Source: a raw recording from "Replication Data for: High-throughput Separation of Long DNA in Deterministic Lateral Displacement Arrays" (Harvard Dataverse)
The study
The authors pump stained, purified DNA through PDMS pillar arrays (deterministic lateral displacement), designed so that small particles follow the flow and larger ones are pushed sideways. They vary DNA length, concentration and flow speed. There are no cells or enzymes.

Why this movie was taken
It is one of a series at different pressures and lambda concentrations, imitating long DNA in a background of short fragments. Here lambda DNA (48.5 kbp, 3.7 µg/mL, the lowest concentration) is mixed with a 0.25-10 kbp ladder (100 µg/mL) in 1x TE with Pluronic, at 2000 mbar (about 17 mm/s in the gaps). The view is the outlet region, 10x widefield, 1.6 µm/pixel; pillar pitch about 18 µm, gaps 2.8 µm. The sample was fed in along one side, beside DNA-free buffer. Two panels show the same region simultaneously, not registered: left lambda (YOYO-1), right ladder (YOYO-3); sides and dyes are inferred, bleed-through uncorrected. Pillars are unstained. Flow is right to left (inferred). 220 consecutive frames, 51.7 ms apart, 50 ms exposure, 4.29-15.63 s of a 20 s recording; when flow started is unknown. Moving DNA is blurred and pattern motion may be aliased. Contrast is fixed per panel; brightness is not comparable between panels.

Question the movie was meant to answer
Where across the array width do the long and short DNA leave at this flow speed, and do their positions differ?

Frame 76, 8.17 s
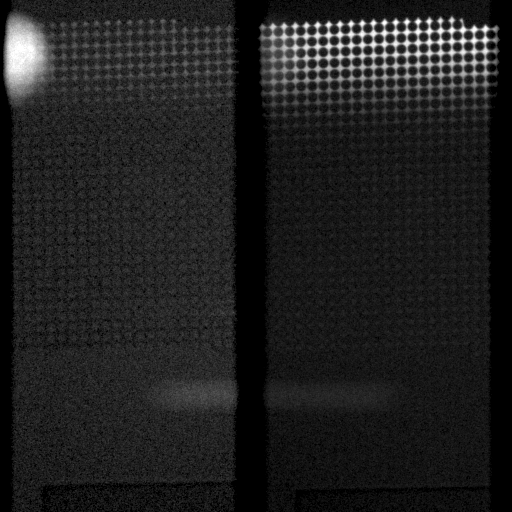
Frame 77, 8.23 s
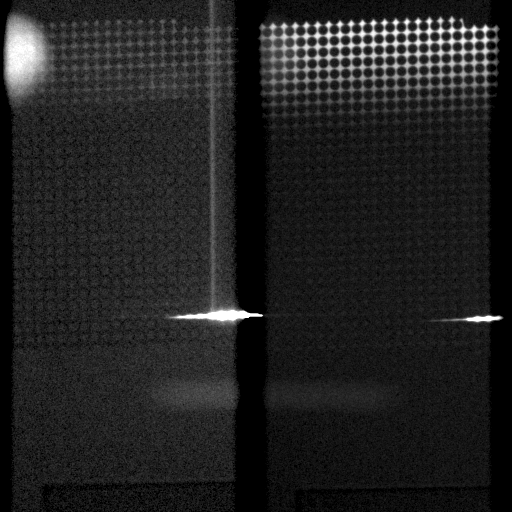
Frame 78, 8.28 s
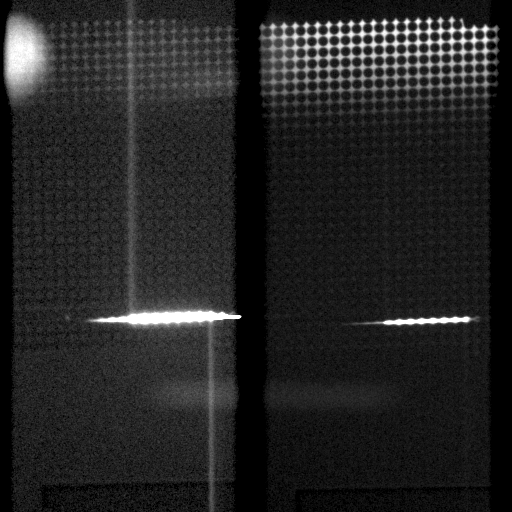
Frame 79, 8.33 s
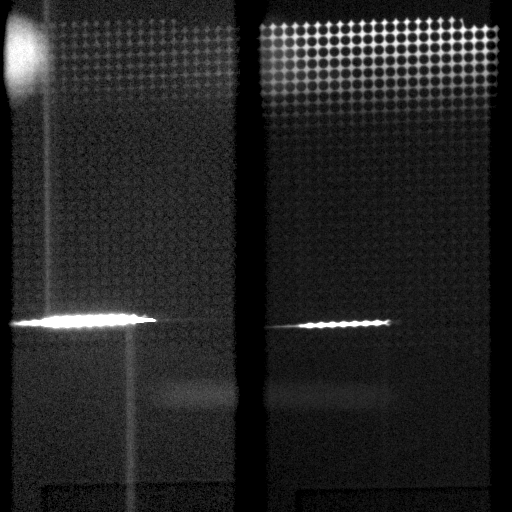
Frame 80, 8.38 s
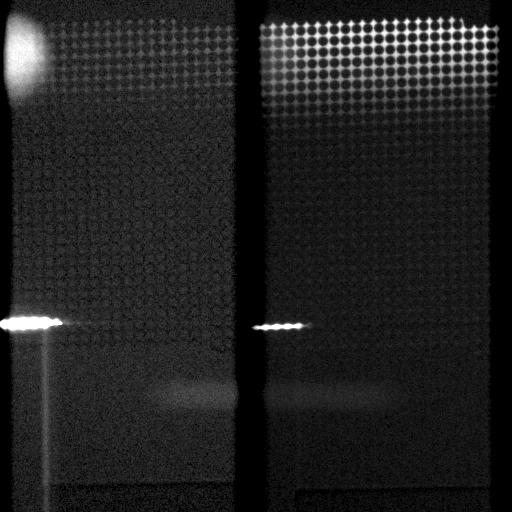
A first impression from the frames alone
A very large, drawn-out DNA-like tangle creeps through 2.8 µm gaps at a small fraction of the flow speed without visibly breaking up. Seen: readout smears put the body at about 2.5-3 mm/s over successive exposures, against about 17 mm/s stated for the gaps. Its core is roughly 65 µm long and over 100 µm with its tapered ends. It keeps to one row, and the next frame shows no bright fragment left on the pillars. Known: large particles bump along pillar rows. Inference: a soft tangle of many lambda molecules, held back by friction on many pillars at once, reaches a steady sliding speed instead of catching, tearing or clogging. The background mentions no such object. It suggests that very long or aggregated DNA could pass a fine array at high pressure. Stained debris or a fibre remains possible.

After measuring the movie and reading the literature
One bright clump lags the flow between pillars
One very bright, compact clump, perhaps tangled stained DNA, slid along a lane of the pillar array at 2.6 mm/s, slower relative to the liquid than the four other bright clumps found in three movies; what it is made of and why it lagged were not tested.

What cannot be tested comes first. No DNA-free or enzyme-treated run is in this set, and depth is not resolved, so the material, softness and cause of slowing are inference. The slow object occurs once, and in none of four other movies.

What is seen is nonetheless real. Between 8.23 and 8.38 s a saturated object moves down one tilted lane on the fully bumped side, in both panels. Readout smears act as time stamps and give 2.5-2.6 mm/s, about 4% faster in the second interval.

Its size was misjudged. The long streak is motion blur: its bright part, 85-87 pixels, barely exceeds the 81-84 pixels travelled per frame, and the smear is roughly 11-13 µm wide. The core is about 10 µm. A dim front tail, 46-57 µm, appears in three of three usable frames and a shorter rear one in three of three.

Its slowness was overstated but is not an illusion. The 17 mm/s is flow divided by the narrowest cross-section; between gaps the liquid slows. A two-dimensional calculation puts average liquid speed at 0.27-0.54 of that, depending on pillar shape, so the object moves at roughly a quarter to a half of the mean. Five bright bumped clumps could be compared across three movies. This one moves at 0.15 of gap speed; the other four move at least at 0.41, at least at 0.41, at 0.7, and at least at about 0.3 (likely 0.7-1.0). The 0.7 value comes from two agreeing methods. One in five is too few to relate speed to size.

The claim that it does not break up is unsupported. Faint fluorescence runs through its lane and a neighbouring lane in the third of a second before it arrives, and those lanes stay dark in the rest of the movie. But only one of five clumps has such a precursor, and whether it was shed or merely travelled nearby is unknown. No bright residue is left.

The favoured reading is a soft lump of stained lambda DNA rubbing on pillars while liquid slips past. Against it, the panel ratio differs from another streak's, and the DNA and dye solutions were unfiltered, so stained debris remains a serious rival, as does a clump near the floor or roof.

Clipping hides the true brightness, but raw consecutive frames rule out averaging as the source of the movement. The source paper proposes entangled 'super-molecules' but, in the text I read, reports no single slow clump. Gels squeezed through capillaries against wall force are known. What remains new is one measured lag: a modest case of a familiar kind.

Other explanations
(a) Stained or autofluorescent debris, fibre or PDMS flake, about 27%. For: DNA and dye solutions were the only ones not filtered; single event; display colour ratio differs from frame 59. Against: left-panel dominance as in the other streaks, dim tails and faint material ahead, none decisive. A rigid body under 2.8 µm wide and 10 µm long would also pass. 
(b) An ordinary clump near floor or roof, where flow is slower, about 12%. For: depth unresolved. Against: 4 of 4 other clumps are faster, but that does not exclude it. 
(c) String of separate objects, about 2%: the smear has a single narrow peak. 
(d) Camera artefact, under 1%: it moves, appears in both panels and follows the lane. The smears and the counter-moving glow at the top are optical/readout effects of a real object.

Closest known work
PMC4657056 (opened by passages), nearest for mechanism: microgels wider than a capillary are pushed through, wall force balancing flow friction, front stretched into the constriction. Differs: one constriction, synthetic gel, no DNA. 
PMC9611613 (source, opened), nearest for system: same device, entangled DNA proposed to move as a super-molecule. Differs: no single clump or speed in the text read. 
PMC10893274 (opened by passages): DNA waves in pillar arrays; no discrete slow clump in the passages read. 
PMC10603618 (keyword search for aggregate, clump, cluster, debris: no match). 
PMC5446400, PMC13197843 (abstracts only): tumour-cell clusters; cells, not DNA. 
LEFT AS NEW: one clump with a measured lag, in a DNA-sorting array.

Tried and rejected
Rejected: the 65 µm core (motion blur); direct comparison of 2.6 with 17 mm/s; the idea that all bumped clumps are this slow (4 of 4 others faster). Checked the dead-time calibration (0.65-0.92 ms, mean 0.79): it predicts 5.1 mm/s (4.4-6.2) for the 1000 mbar clump, and streak edges give 5.1-5.2 independently. The 2000 mbar clump lacks such a check. Precursors: looked for in all 5 clumps, found in 1. 
Could processing have produced it? Averaging or projection, no: frames are raw and consecutive, and the background was only subtracted. Clipping and gamma hide the internal profile and true brightness, so tail fractions and molecule counts are not given; exposure blur did produce the apparent length. The excerpt (11.3 of 20 s) limits the event count. 
Limits: 2D flow model, pillar shape and depth unknown to me; smear tilt too small for an independent speed.

